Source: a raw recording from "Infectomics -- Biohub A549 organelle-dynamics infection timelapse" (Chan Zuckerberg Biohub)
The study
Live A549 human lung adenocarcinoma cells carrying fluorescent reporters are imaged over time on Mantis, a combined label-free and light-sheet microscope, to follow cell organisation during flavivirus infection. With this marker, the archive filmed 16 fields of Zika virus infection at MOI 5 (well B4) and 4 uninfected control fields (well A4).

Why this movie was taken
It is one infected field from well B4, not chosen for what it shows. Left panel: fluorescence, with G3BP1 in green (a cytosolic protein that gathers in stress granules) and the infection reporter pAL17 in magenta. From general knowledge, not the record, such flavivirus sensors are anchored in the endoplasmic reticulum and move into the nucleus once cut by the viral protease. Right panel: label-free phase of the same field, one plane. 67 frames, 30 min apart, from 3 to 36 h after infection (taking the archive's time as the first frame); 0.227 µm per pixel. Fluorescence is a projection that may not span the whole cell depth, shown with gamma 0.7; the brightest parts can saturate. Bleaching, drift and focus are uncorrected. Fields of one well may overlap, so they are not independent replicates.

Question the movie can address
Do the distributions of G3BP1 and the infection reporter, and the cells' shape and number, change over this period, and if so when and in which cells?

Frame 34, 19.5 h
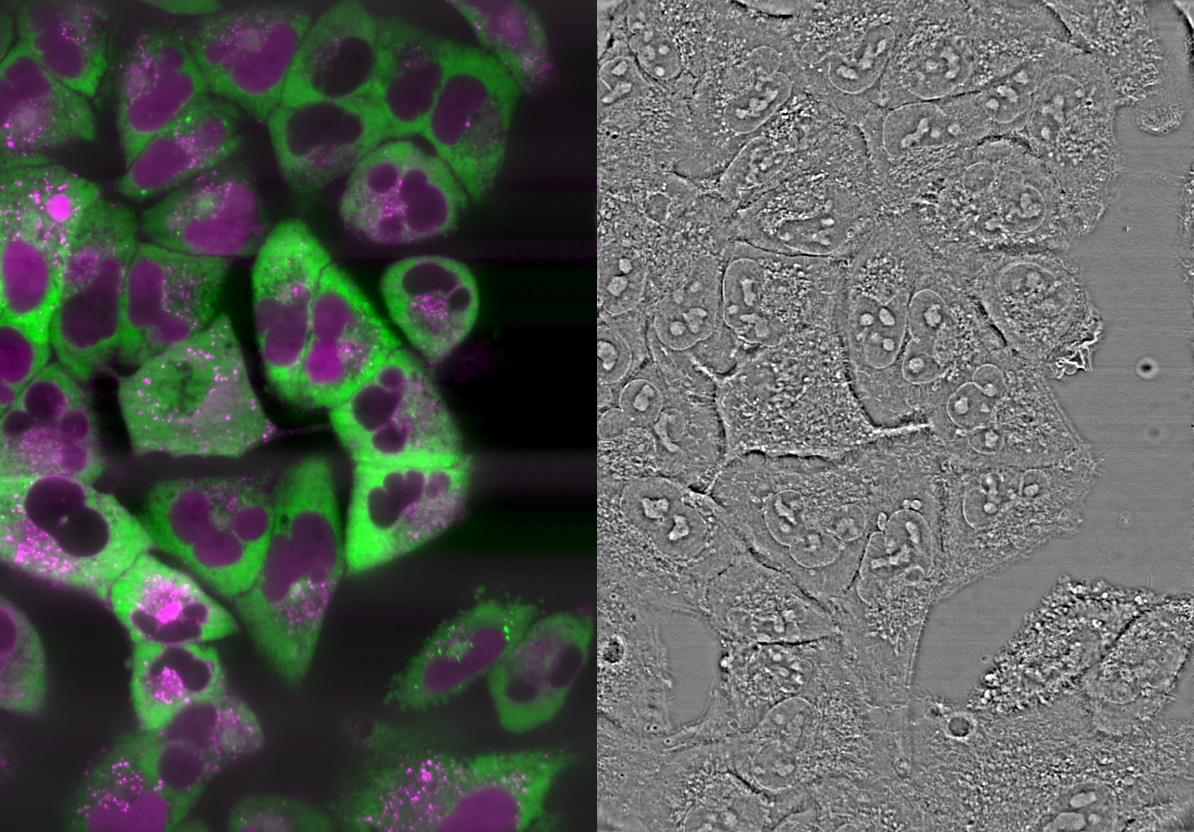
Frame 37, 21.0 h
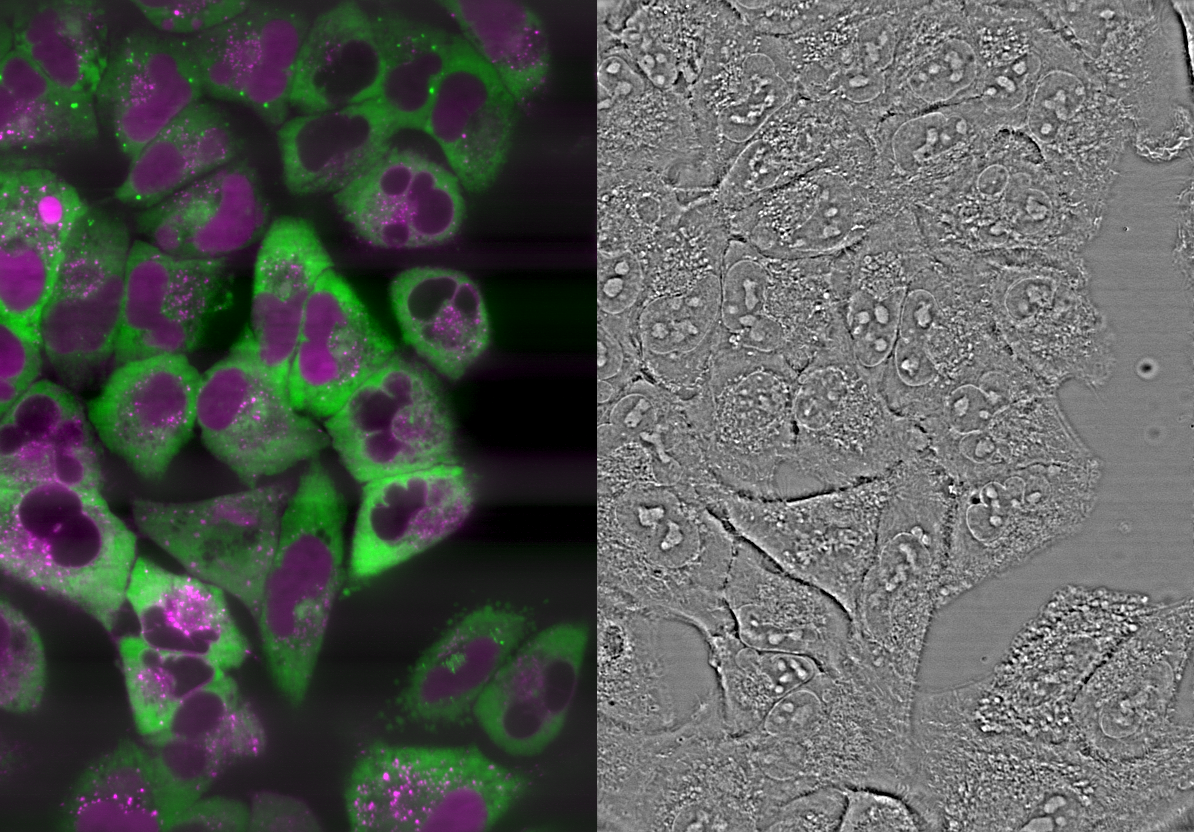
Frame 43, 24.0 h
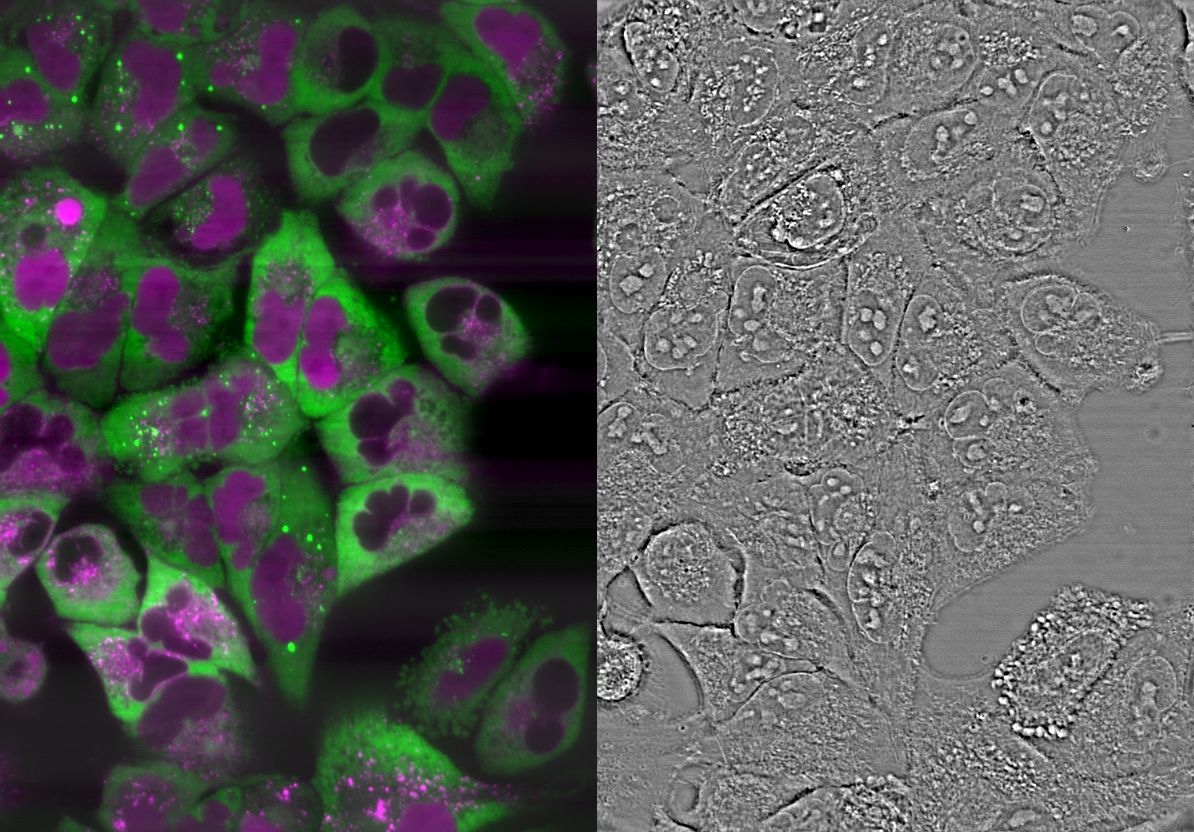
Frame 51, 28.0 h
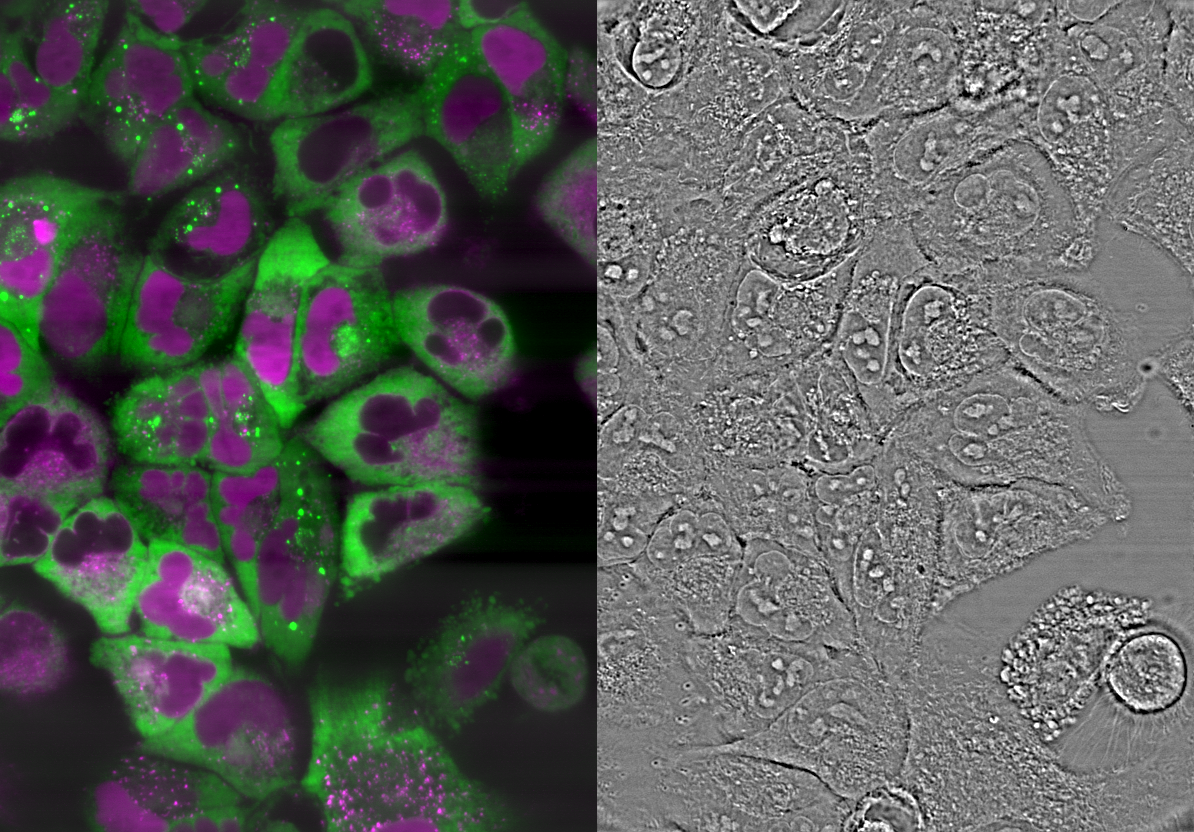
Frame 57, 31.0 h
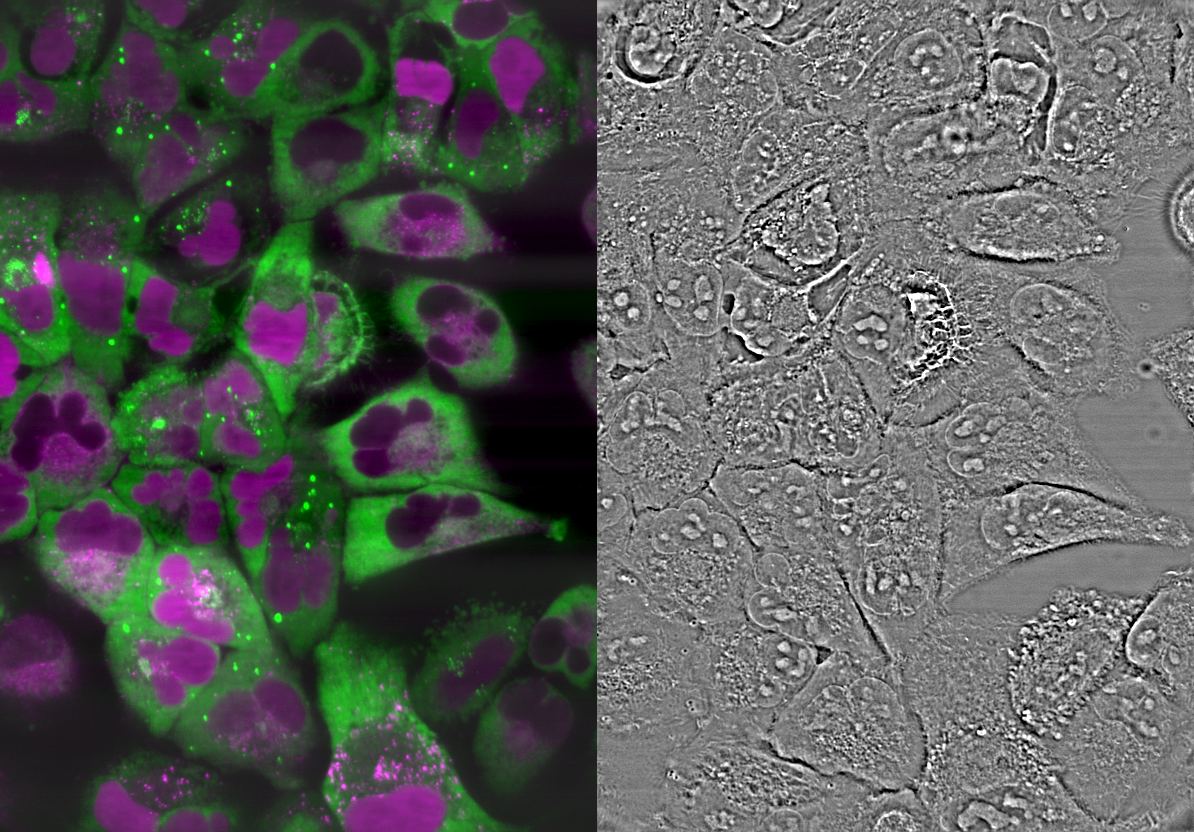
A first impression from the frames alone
Diffuse G3BP1 drops sharply at the same time as foci appear. Seen: the elongated cell is among the brightest in diffuse G3BP1 at 20.5 h and clearly dimmer by 22.5 h, when a few large foci are present. The right cell of the bright pair matches its partner at 24.5 h, but by 25.5-26.5 h it is distinctly dimmer and carries foci, while the partner stays bright and smooth. The partner argues against bleaching or a field-wide drift. Inference: the few foci look too small to hold all the lost signal. Possible causes are thinning, swelling and dilution, G3BP1 loss or degradation, or movement out of the projected slab. The earlier notes treat the foci as simple condensation and do not mention this loss.

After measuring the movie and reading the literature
G3BP1 dimming does not track granule onset
In five Zika-infected cells measured as bright G3BP1 granules appeared, none lost more than about 12% of its total G3BP1 signal in that half hour, and the striking dimming mixes a brightness change shared with the uninfected well and shifts between neighbouring cells.

The question was whether Zika-infected cells lose diffuse G3BP1 when foci form, beyond what the foci could hold. First, what cannot be tested: signal through the full cell depth and cell thickness. These movies are projections with gamma and saturation, which could themselves produce such dimming, so a true loss is not excluded.

Foci rise from about 20 to about 105 objects in the main movie, and rise in both other infected fields opened, but not in the one control field. The infected fields share a well and are not independent.

In the elongated cell the dimming is real: raw diffuse green falls 28% from frame 36 to 40. Foci first appear at frame 39. The part before foci is largely a 10-11% fall shared by all four movies, including the uninfected well, at frames 36-38. Against this reading, the control-normalised signal falls again at onset, 0.223 to 0.188 over two frames, before returning to 0.209. Total signal in the onset frame is up 8% with redrawn outlines but down 4-12% with fixed ones. Foci gain about 4% of the signal, underestimated by saturation. The balance is therefore within error, not a demonstrated loss. A foci-free neighbour dims more.

The right cell of the pair does dim, normalised 0.270 to 0.200 between frames 43 and 46, with foci at 45. Its total falls only 7% at onset but 45% over the three frames, partly because its outline shrinks. The partner, taken as stable, gains about 60% of that. A fixed region around both loses 5%, or 13-14% over wider windows. A boundary opens between them. Shifting cytoplasm within the projection is my inference. The cell disintegrates at frames 57-58, so early deterioration may contribute.

In all, five cells were measured at onset. None lost more than 12% of total signal in that frame. Within three frames two fell strongly, the right cell and one in another field that moved in a fixed region. One isolated cell shows clean condensation with unchanged total (1678 to 1672). Diffuse falls of at least 26% over three frames are common without infection: 17.5% of control blocks, against 16-23% in infected movies, movement included.

The nearest paper opened reports a modest G3BP1 decrease in population blots of Zika-infected Huh7 cells, without a detected cleavage product. Only the timing against focus onset would be new, and it is not established. The mechanism is untested. Full-depth single-cell totals aligned to onset and death would settle it. Interest is low.

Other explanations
1. Real fast G3BP1 loss (degradation or cleavage) near onset. For: R falls and only about 60-77% of its fall is offset nearby; E's fixed-outline diffuse falls 16% in two frames against a foci gain of about 4-5% of signal; C falls later. Against: 0 of 5 lose more than 12% in the onset frame; E rebounds at frame 41; similar falls occur in the control. About 10%.

2. Thinning, swelling or movement out of the slab. Fits E and R and overlaps with the best explanation; cannot be tested without depth. About 15% as the main cause in both cells.

3. Leakage from R before death. For: it disintegrates at 57-58. Against: nuclear reporter is kept and a G3BP1 patch persists for hours. About 5%.

4. Transfer of cytoplasm from R to L. For: reciprocal change. Against: a boundary opens between them. About 4%.

5. Bleaching alone. Against: abrupt steps and partial recoveries shared by all movies. About 1%; it may add to slow dimming.

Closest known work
PMC6613768 (opened at passages) is nearest: Zika in Huh7 cells at MOI 1 and 5. Western blots show 'a modest decrease in G3BP1 levels', no cleavage product, degradation raised as a possibility; the virus inhibits arsenite-induced granules. Same: virus and protein. Differs: population blots at 1-3 days, other cell line, no single-cell timing. Left as new: only the timing of loss against focus onset, which is not established here.

PMC5531678 (abstract in search only): Zika impairs granule assembly under oxidative stress.

PMC11236161 (abstract in search only): NS2B-PP1alpha promotes eIF2alpha dephosphorylation and limits granules.

PMC9640912 (opened at passages): ER-anchored flavivirus protease reporter that moves to the nucleus; supports how the reporter is read.

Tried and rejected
Patch tracking by cross-correlation was discarded because discs drifted onto nuclei or neighbours; cell B had no usable measurement. Two scripts gave missing or partial output and were rerun. A first foci threshold counted control texture (396-597 objects); a stricter one leaves a control background of 8-31.

Results against a simple reading: D-left dims before its foci (normalised 0.276 at frame 42, 0.221 at 44) and on to 0.151 at 48; D-right dims 0.158->0.081 (42->46) with almost no detected foci; C's total falls 32% after onset. Foci-free regions also fall over three frames in their worst windows: other2 ref 0.143->0.085 (42->45; total -16%), other4 large cell 0.244->0.148 (43->46; total -10%), showing how noisy local medians are.

My first report gave E's total as not falling. That held only for outlines redrawn each frame; fixed outlines give -4% to -12%.

